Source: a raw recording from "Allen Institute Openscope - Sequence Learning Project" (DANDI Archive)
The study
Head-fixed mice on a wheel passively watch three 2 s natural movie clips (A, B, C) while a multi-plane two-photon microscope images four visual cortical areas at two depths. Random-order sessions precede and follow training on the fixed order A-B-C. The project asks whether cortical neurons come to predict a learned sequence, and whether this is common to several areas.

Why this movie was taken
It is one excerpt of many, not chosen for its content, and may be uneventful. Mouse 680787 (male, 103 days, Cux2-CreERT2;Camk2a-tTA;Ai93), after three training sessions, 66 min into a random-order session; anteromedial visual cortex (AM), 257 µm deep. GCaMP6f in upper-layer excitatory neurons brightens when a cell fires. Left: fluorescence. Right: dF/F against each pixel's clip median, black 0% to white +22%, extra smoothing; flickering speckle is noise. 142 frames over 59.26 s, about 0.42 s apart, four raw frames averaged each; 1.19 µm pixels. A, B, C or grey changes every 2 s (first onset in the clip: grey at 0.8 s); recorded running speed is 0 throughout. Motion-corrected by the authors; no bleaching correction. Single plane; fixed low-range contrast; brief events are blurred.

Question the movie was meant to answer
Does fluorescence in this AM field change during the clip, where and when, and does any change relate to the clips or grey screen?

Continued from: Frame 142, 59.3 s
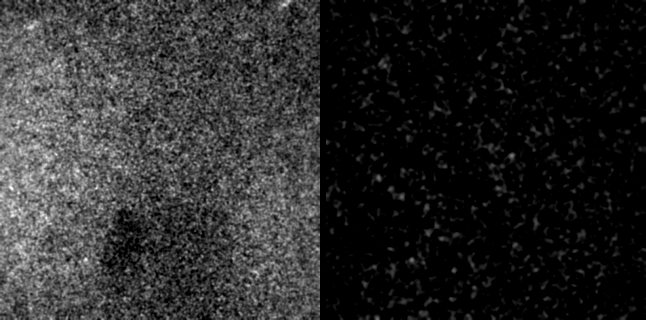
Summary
In AM, spikes admit calcium that brightens GCaMP6f in excitatory neurons, and the signal fades as calcium is cleared. Over this minute, at least four neurons fired briefly against dim, fluctuating neuropil. One upper-edge neuron burst at 8.8 to 9.2 s and again, building from 31.5 to 32.8 s. A lower-right neuron was bright at 27.3 and 27.7 s and possibly weakly active at 48.8 to 50.0 s. A lower-left neuron fired at 45.4 s. The upper-left neuron, visible at rest throughout, fired at 41.2 s, at 51.3 s and from 54.2 to 54.6 s, recovering by 56.3 s. A structure cut by the upper edge near the right corner probably fired weakly at 52.1 s. Silence elsewhere is weak evidence: in this mouse line, large-field imaging misses most one- and two-spike events (PMC8060029).

The neuropil rose weakly and field-wide, as at 10.9, 17.7, 25.6, 34.0 and 55.1 s, and was lowest at 48.3 to 50.0 s. Shared weak input is plausible, since V1 neuropil fluctuates coherently over at least 200 µm apart from the stimulus (PMC5519560), but a change in detected light could look the same. The tissue did not shift sideways; softer texture makes focus a real alternative only in a few low periods, such as 24 to 25 s and 48.8 to 50.0 s.

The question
The movie answers this partly. Fluorescence clearly changes in single neurons at the upper edge, lower right, lower left and upper left. Diffuse changes are clear, but their origin is not.

A stimulus link is not shown. Bursts at 27.3, 41.2 and 51.3 s start 0.3 to 0.5 s after clip C appears, and the 45.4 s burst about 0.5 s after grey replaces clip A. Yet the 31.5 and 54.2 s signals begin during grey, and the upper-left neuron stays silent at C onsets at 6.8, 14.8 and 26.8 s. Neuropil level has no consistent phase, does not differ reliably between clips and grey, and makes its largest step, at 25.6 s, in the middle of 8 s of grey.

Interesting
1. The upper-left neuron fires only late, twice just after clip C. It could prefer C, but with two events, and one burst in grey, this is a guess. Its resting brightness could mean high expression or high basal calcium. Whole-session traces aligned to clip identity would test this.

2. Somata and neuropil need not be driven together: the lower-left neuron fires at 45.4 s while the neuropil is near its lowest. Neuropil may report input from elsewhere. Confidence is moderate. Neighbouring planes, axial-motion estimates and pupil tracking in this stationary mouse could separate arousal from optical change.

3. The upper-edge signal builds during grey before the 32.8 s change. The same neuron also fires in the previous day's training session, so it is reliably active, but spontaneous firing is as likely as anticipation. Comparing many trials before and after training, with expected and unexpected transitions and identical preceding stimuli, would test it.

